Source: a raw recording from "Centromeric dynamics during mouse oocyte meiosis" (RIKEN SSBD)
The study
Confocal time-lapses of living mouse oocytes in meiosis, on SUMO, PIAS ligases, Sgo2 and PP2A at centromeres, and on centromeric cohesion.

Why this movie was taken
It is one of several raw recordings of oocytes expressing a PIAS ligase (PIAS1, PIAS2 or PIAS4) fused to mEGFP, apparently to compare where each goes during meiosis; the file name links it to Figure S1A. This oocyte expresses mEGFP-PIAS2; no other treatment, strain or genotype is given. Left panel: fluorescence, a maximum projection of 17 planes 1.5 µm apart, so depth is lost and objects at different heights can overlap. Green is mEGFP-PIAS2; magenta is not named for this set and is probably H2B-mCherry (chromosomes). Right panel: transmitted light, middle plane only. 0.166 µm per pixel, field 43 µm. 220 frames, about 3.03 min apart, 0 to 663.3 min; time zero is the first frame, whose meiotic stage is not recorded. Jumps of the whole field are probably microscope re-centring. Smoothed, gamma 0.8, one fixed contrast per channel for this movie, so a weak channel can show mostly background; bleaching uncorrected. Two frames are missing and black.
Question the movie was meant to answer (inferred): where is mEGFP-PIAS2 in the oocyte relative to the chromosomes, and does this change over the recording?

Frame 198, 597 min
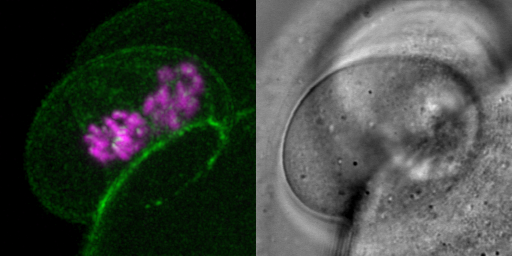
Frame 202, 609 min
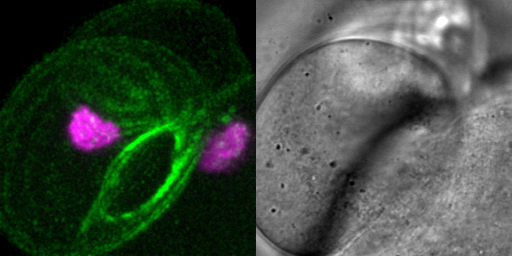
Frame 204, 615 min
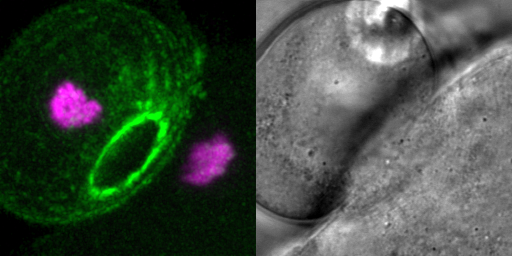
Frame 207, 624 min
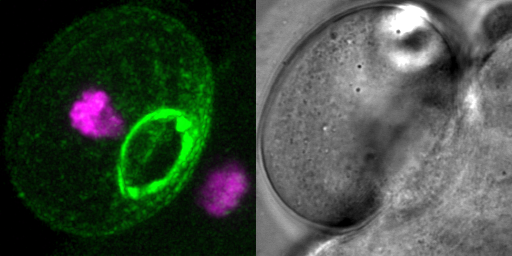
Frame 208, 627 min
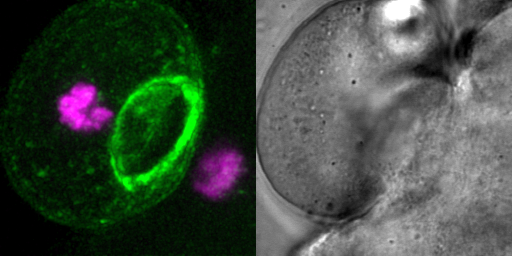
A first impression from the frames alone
MEGFP-PIAS2-channel signal appears at the cortex at anaphase and becomes the brightest structure after nuclear breakdown. Seen: through prometaphase and metaphase the cortex is barely brighter than cytoplasm. From about 582 min the bulging cortex is outlined, and by 609-630 min the furrow ring far exceeds both cytoplasm and chromosomal spots. The main-cell cortex remains much weaker, even at 663 min. Known: PIAS ligases are mainly nuclear or chromatin proteins, so cortical signal would be unexpected. Inference: PIAS2 may bind the anaphase actomyosin cortex after Cdk1 falls, perhaps allowing local SUMOylation. The alternative is folded or edge-on cortex stacked in a maximum projection, or a disturbed membrane. My notes say a second PIAS2 oocyte (L2) had a much weaker boundary, so this may be specific to the abnormal division here.

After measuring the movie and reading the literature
PIAS2 signal at furrow in one dividing oocyte
In one of three recorded mouse egg cells carrying a tagged nuclear SUMO enzyme (PIAS2), the tag's signal brightened on the cell surface near the chromosomes before division became visible and then strongly filled the cleavage furrow; the cause is untested.

PIAS2 is a SUMO ligase expected in the nucleus and on chromosomes. In this one mouse oocyte its green fusion became brightest at the cell surface during division. Strong signal of this kind was seen in 1 of 3 PIAS2 oocytes, and the controls that would settle its meaning (single planes, membrane marker, mEGFP alone, uninjected cells) do not exist in this dataset.

What is seen. The fusion is nuclear first, then marks chromosomal spots. The rim of the cell is dimmer than the interior through metaphase (0.80 ± 0.03) and rises from about 530 min to 1.41 at 579 min, the first frame with a bulge. Within 12 µm of the chromosomes it goes from about 0.8 to 1.93; beyond 21 µm it stays near 0.8. The signal then outlines the lobe and fills the furrow, at 14-16 times cytoplasm at 624-630 min, partly clipped. Magenta does not follow. So the first reader's observation holds, with an earlier, local start.

Could projection have made it? In part. The chromosome plate turns end-on as the rim rises, so rotation may have moved an existing patch to the outline and shifted the apparent onset. The parallel arcs look like slices through a curved surface. But a maximum projection does not add planes, and the furrow's excess over cytoplasm is 8-18 times that of the free lobe edge, more than two apposed membranes would give. Some surface-bound pool is needed.

What counts against it. L2, with bright centromere spots measured in the same frames, shows no rim and only a small furrow spot, one frame of which exceeds its own earlier background. L1 is too noisy: its rim reaches 1.08 without division. PIAS1 L11 has a faint patch between chromosome sets, but its maximum does not exceed an earlier frame; PIAS1 L13 shows no rim; PIAS4 shows no cortex. The distance-resolved test was not run on L2. The L3 division also looks disturbed.

My reading: in this oocyte a pool of the fusion, intact or truncated, associates with the spindle-side surface and the furrow. A sample-specific cause remains a serious rival. Binding partner, Cdk1 trigger and local SUMOylation are untested.

The source paper was not found and the record is silent. The nearest paper opened reviews yeast Siz1, a nuclear ligase of the same family that exits in M phase and sumoylates septins. What remains as new, if real, is a mammalian PIAS2 fusion at oocyte cortex and furrow; ten searches found no report of it.

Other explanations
1) Geometry: edge-on, tilted or folded membrane in a maximum projection, plus rotation of the cell. For: plate rotates as the rim rises; slice-like arcs; later a folded rounded body. Against: a maximum does not add planes; a rim needs some surface-bound pool; same projected-distance rim was flat earlier; two apposed membranes alone would not give 8-18 times. It probably amplifies the ring and may shift the apparent onset; as sole cause about 0.1.
2) Truncated or overexpressed fusion, or damage in this oocyte, making the green tag stick to cortex. For: absent in L2, disturbed division. Expression cannot be compared because contrast is set per movie. About 0.25.
3) A different or mixed construct (an anillin-like protein is nuclear, then cortical, from established knowledge). For: one oocyte only. Against: chromosomal spots like L2's; no sign in the record. About 0.1.
4) Autofluorescence or dying cell: no matching magenta, chromosomes still separate. A green-only autofluorescence is not excluded without uninjected oocytes. About 0.05.
5) Display contrast: one scale per movie and within-frame ratios; rejected.

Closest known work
PMC3216068 (opened), nearest: in budding yeast the SUMO E3 ligase Siz1 is mostly nuclear, exits in M phase and sumoylates septins; septin SUMO lasts from anaphase onset to cytokinesis. Same: a nuclear ligase of the Siz/PIAS family (family from PMC11142376 abstract) acting at the division site. Left as new: visible build-up of a mammalian PIAS2 fusion on oocyte cortex and furrow, in one cell, substrate unknown.
PMC8600141 (opened): human septins are sumoylated; non-sumoylatable forms cause late cytokinetic defects. No PIAS2 or oocyte in the passages returned.
PMC8013787 (opened): passages returned concern cohesin protection, not PIAS or cortex.
PMC3179692 (abstract): chromosomes induce an actomyosin cap and ring in mouse eggs; no PIAS.
PMC7390632 (abstract): SUMO on KIF4A in abscission; midbody.
PMC5222697 (abstract): PIAS/GEI-17 in worm oocytes, between chromosomes.
PMC11142376 (abstract): a plant SIZ1 variant mainly at the plasma membrane.

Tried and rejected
Display contrast: rejected, ratios are within frame. Magenta bleed-through or shared autofluorescence: red on ring about equals red beside it. Closeness to chromosomes alone: same projected-distance bins were flat earlier, though true 3D distance is unknown. Two apposed membranes alone: excess too large. The non-chromosome maximum is confounded by chromosome halos and isolated spots (up to 3.4x in L3, 3.5x in L2, 6.1x in L11 before division) and by noise in L1 (up to 6.5x, no visible ring), so weak patches in other movies are not counted as repeats. Late L3 chromosome maxima can include overlapping ring signal and were not used. Not run: distance-resolved rim in L2.

